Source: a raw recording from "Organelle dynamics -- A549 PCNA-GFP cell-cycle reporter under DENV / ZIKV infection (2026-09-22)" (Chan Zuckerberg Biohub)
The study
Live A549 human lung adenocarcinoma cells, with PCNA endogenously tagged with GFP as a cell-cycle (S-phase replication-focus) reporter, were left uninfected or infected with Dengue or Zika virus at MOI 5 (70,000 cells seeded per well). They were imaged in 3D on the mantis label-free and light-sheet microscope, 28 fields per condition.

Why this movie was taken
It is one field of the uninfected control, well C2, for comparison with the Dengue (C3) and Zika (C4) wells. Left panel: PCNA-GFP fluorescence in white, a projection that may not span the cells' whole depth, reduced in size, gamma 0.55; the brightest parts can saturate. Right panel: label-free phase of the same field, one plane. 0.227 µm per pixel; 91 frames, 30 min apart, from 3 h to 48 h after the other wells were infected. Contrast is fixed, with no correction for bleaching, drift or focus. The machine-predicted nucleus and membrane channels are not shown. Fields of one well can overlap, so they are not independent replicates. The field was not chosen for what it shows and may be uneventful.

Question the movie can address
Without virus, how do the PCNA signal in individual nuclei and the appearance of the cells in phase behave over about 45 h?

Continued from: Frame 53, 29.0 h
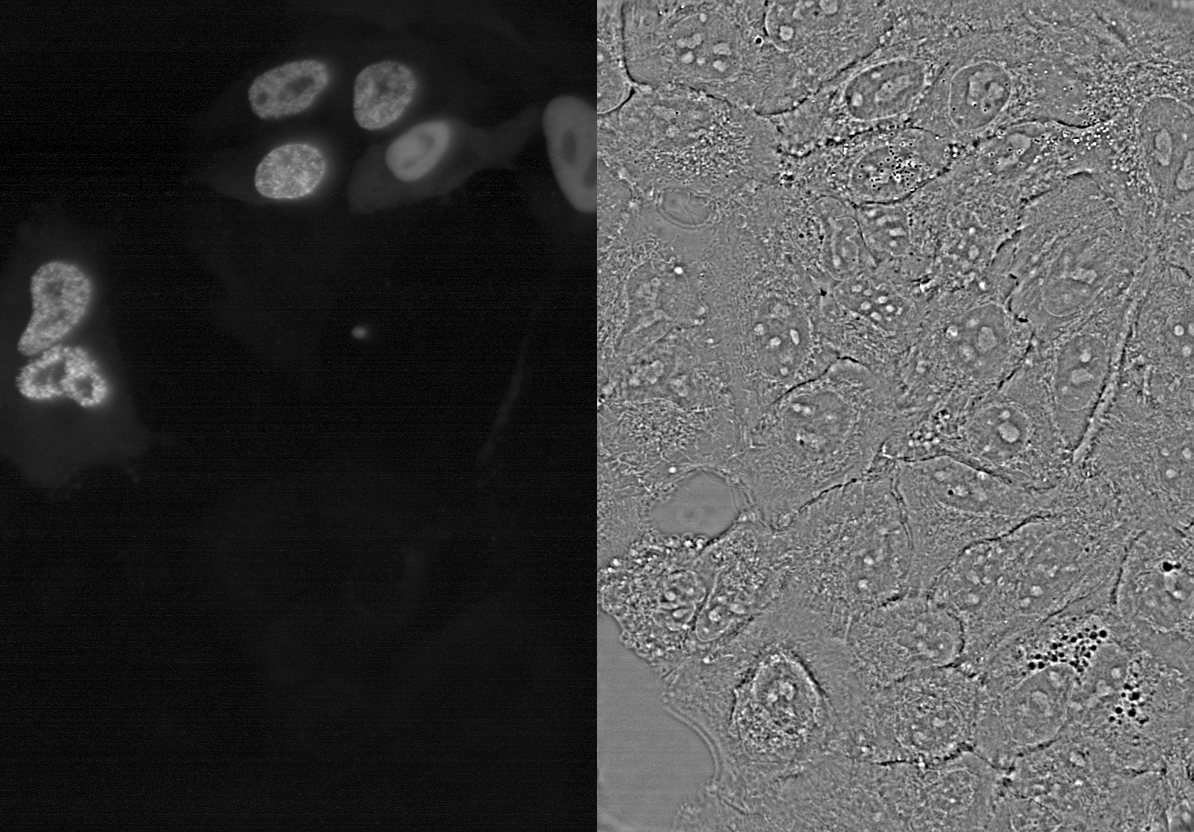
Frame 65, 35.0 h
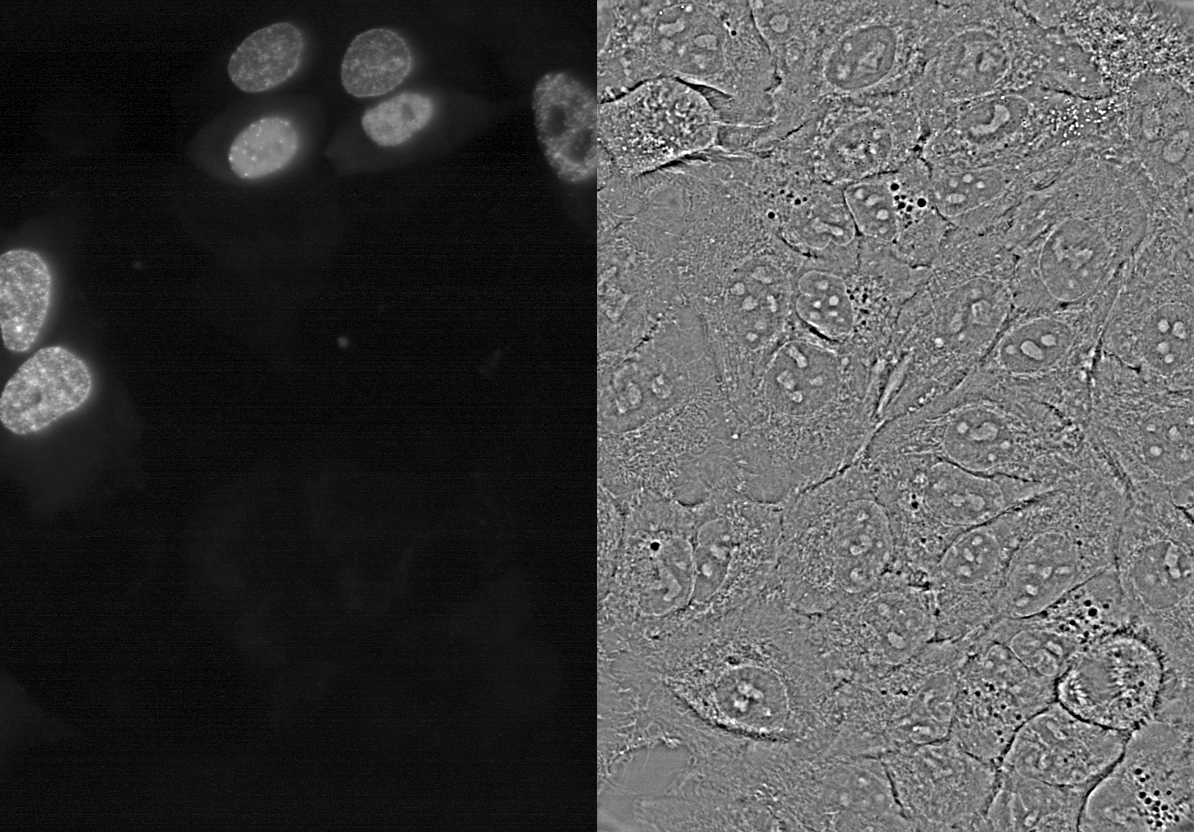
Replication ends in one older daughter as the last two smooth nuclei start it. In the finishing nucleus, foci coarsen and brighten by 34.0 h; by 35.0 h PCNA is mostly diffuse, with a few mainly peripheral spots, as clamps unload from the last domains. This is the daughter that began at 20.5 h, so its S phase has lasted about 14.5 h.

The fourth older daughter is smooth until 31.5 h and patchy at 32.0 h, after about 24 h in G1, nearly twice the 12 to 13 h of its own sister, the cell now finishing. The large nucleus, smooth at 34.0 h, shows faint spots at 34.5 h and clear foci by 35.0 h. After 31 h without replication or mitosis it was evidently not permanently arrested. Long G1 or reversible quiescence would explain this, but its area, larger than that of any nucleus seen in G2 here, leaves open a polyploid G1 or re-replication from G2. The younger pair and two remaining older daughters keep replicating.

In the lower patch, an unlabelled cell divides around 32.0 h and reflattens; by 35.0 h another shows two separated chromosome-like bands, probably anaphase. Spreading cells have nearly closed the lower substrate gap.

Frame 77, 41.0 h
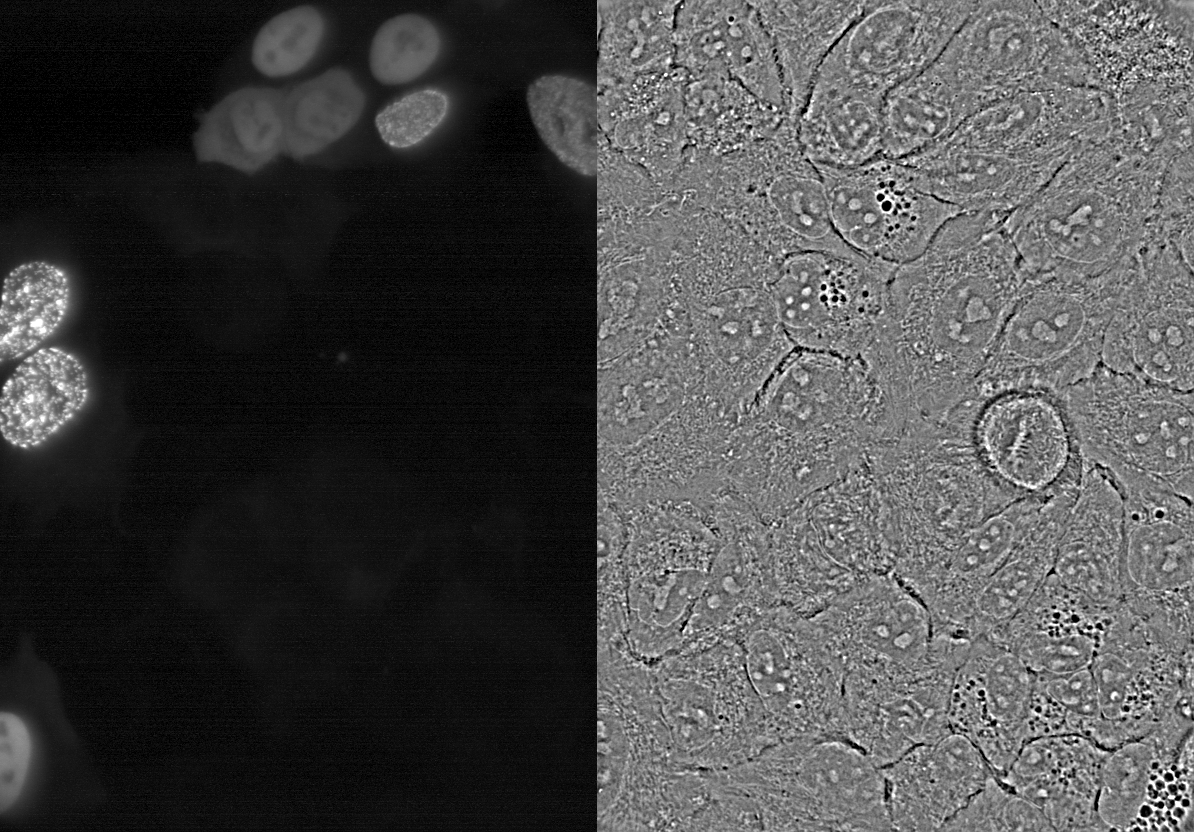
One of the four older daughters completes a full cell cycle, while two others finish replicating. The cell that was leaving S at 35.0 h is smooth through 36.0 and 37.0 h; at 37.5 h its PCNA floods the cell as the envelope breaks down, and by 38.0 h it is two touching daughters. Their nuclei then slowly reappear by reimport. Its G2 lasted about 1.5 to 2.5 h, and birth to division took about 30 h, most of it in G1 and S.

The two nuclei above coarsen into sparse late-S foci, then turn smooth one after the other, by 40.0 and 41.0 h, entering G2. The fourth daughter and the large nucleus keep replicating with fine foci. In the younger pair, foci grow coarser and brighter from 40.0 h, probably marking passage into later S. A smooth, non-replicating PCNA-bright nucleus moves in from the field edge.

Among cells without readable PCNA, the anaphase cell reflattens by 36.0 h, and another has rounded with a metaphase plate by 41.0 h. Spreading cells close the lower substrate gap, yet division continues in the dense layer.

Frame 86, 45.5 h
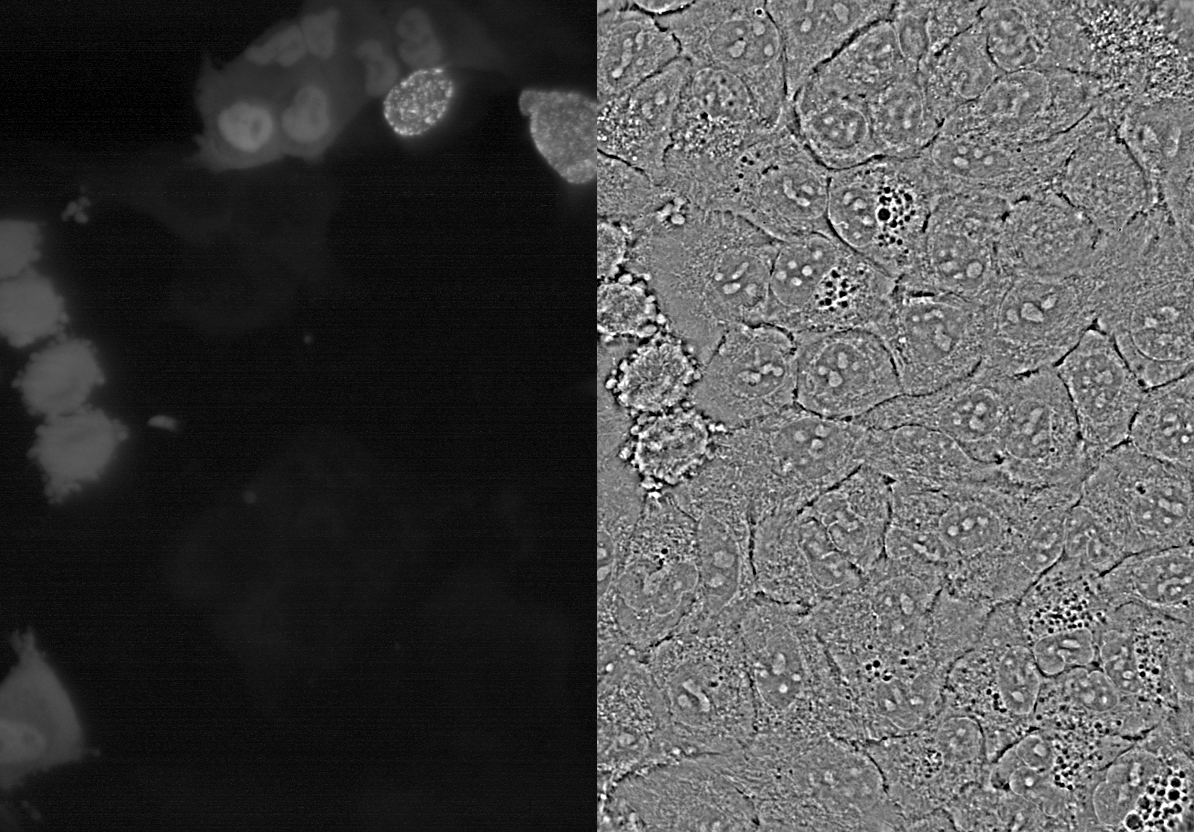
The younger pair finishes replication and divides almost in step, although the two sisters entered S about 2.5 h apart. Their coarse PCNA foci thin over a bright nucleoplasm at 42.0 h and nearly vanish by 42.5 h. After a G2 of about 2 h, PCNA floods both retracting cells at 45.0 h as their envelopes break down, and by 45.5 h four blebbing daughters have formed. Birth to division took about 27 h, with S lasting roughly 15 and 17 h.

The two older daughters in G2 have lost their nuclear outlines by 42.0 h and divide by 42.5 h, after about 35 h; these two are also sisters, dividing together despite starting S about 2 h apart. Their progeny slowly reimport PCNA. Three of the four original daughters have thus completed a cycle. The fourth shows rim foci, then coarser clusters, probably moving through mid toward late S, while the large nucleus still replicates.

The smooth PCNA-bright cell at the field edge also divides: PCNA floods it by 44.0 h, two rounded bodies lie there at 44.5 h, and one respreading daughter shows a nucleus again at 45.0 h. Cells without readable PCNA keep rounding and dividing in the now closed layer.

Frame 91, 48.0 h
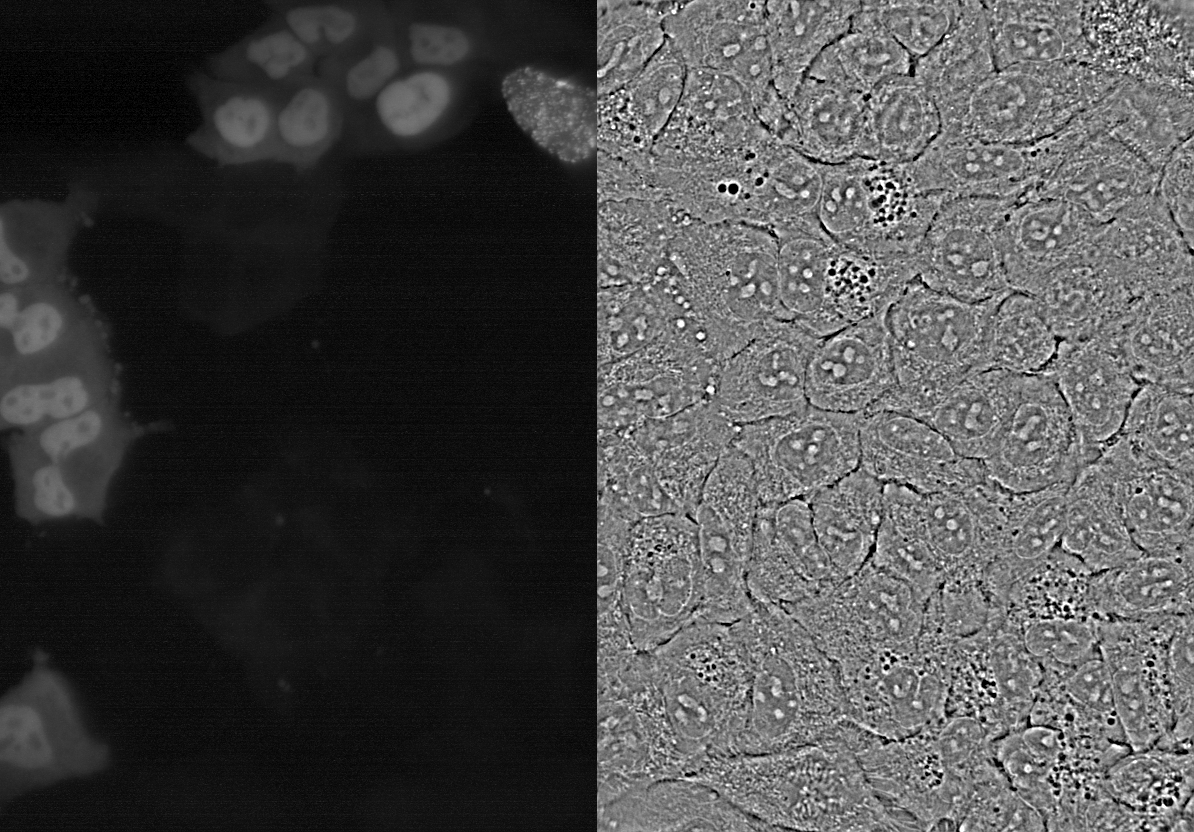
The four youngest daughters leave mitosis and rebuild G1 nuclei, while the fourth original daughter finishes replication. The blebbing daughters have already spread by 46.0 h, and PCNA reimport reveals their nuclei, mostly single elongated bodies. From 46.5 h these draw in at the waist, in places leaving two lobes joined by a thin bridge. Because the lobes appear after a single nucleus has re-formed, deformation as the cells spread is more likely than separate reassembly of stray chromosomes, though segregation errors are not excluded. Refractile bleb remnants linger at their edge, then thin.

In the fourth original daughter, sparse bright foci persist to 46.5 h, then PCNA is smooth at 47.0 h, marking G2; it has not divided by 48.0 h. Its S phase lasted about 15 h, close to its relatives' 14 to 17 h, so their cycles differ mainly in G1. The six progeny of the other three stay smooth, with stronger nuclear PCNA; several of these nuclei are also indented or lobed. The large nucleus is still replicating after 13 h.

The field-edge daughter stays spread with a distinct nucleus. An unlabelled corner cell rounds around 47.0 h and respreads, probably divided. Without virus, the dense layer keeps proliferating to the end.

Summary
PCNA loads onto DNA during replication and spreads through the nucleoplasm when released, so its foci mark S phase. At envelope breakdown it floods the cell, and daughters slowly reimport it. Three of five labelled nuclei were replicating at 3.0 h. The touching pair left S by about 6.5 h and divided by 8.0 h. The tapered nucleus replicated until about 15.0 to 16.0 h and divided by 18.5 h.

Their six daughters entered S between about 20.5 and 32.0 h, after a G1 of roughly 6.5 to 24 h. S lasted about 14 to 17 h where measured, and G2 typically 1 to 2.5 h. Five daughters divided between 38.0 and 45.5 h, 27 to 35 h after birth; the sixth reached G2 at 47.0 h. One large nucleus began replicating only at about 34.5 h, and one labelled cell probably died, collapsing at 22.0 h and then detaching. Unlabelled neighbours also divided and spread, turning an open patch with about 18% bare substrate into a closed layer by 41 h.

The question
The movie answers partly: clearly for the labelled lineages, less so for the population. Uninfected nuclei alternate between smooth PCNA and S-phase foci, interrupted by mitotic flooding and reimport. The 3.0 h frame shows both interphase states, 12.0 h smooth G1 daughters, 25.0 h mixed entry into S, 35.0 h widespread replication, and 48.0 h mostly smooth new daughters beside one replicating nucleus. In phase, cells stay flat and nucleolated, round briefly to divide, often bleb as they respread, and close the gaps. One probable death shows that occasional loss occurs without virus. Most cells have unreadable PCNA, the followed cells are few and related, and a single field cannot establish rates or a viral effect.

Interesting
1. G1 is the variable phase, even between sisters: about 12.5 and 24 h in one pair, 17 and 19 h in another, 6.5 and 9 h in the third, while S differs by only 2 to 3 h overall. In other A549 cultures about a fifth of cells lower CDK2 activity after mitosis in a p21-dependent way, and losing p21 shortens G1 (PMC11876327), so unequally inherited damage or p21 may set this delay. I am confident in the timings for these few cells, not the cause. The large nucleus waited at least 31 h, but it was two to three times the area of the G1 daughters, so it may be polyploid or re-replicating. Test with lineage tracking, a CDK2 activity sensor, p21 staining and DNA content.

2. New nuclei become lobed an hour or two after mitosis rather than forming that way. The last four daughters have mostly single elongated nuclei at 46.0 h and bridged lobes by 46.5 to 48.0 h; their parents were rounded at 18.5 h, lobed by 20 h and rounder again by 35 h, then divided. This suggests deformation during spreading, later relieved as the nucleus grows. Moderate confidence; segregation errors remain possible. Test with histone and lamin reporters through mitosis.

3. Dark droplet clusters are more common in the dense layer at 48.0 h than at 3.0 h, and two other fields of the same uninfected well show the same change. They could be lipid droplets or lamellar bodies, perhaps linked to crowding or medium ageing. Moderate confidence in the increase, low in its identity, since one focal plane can turn droplets dark or bright. Test with BODIPY and LAMP1 or ABCA3 staining at different densities, an important control because flaviviruses are known to alter lipid stores.

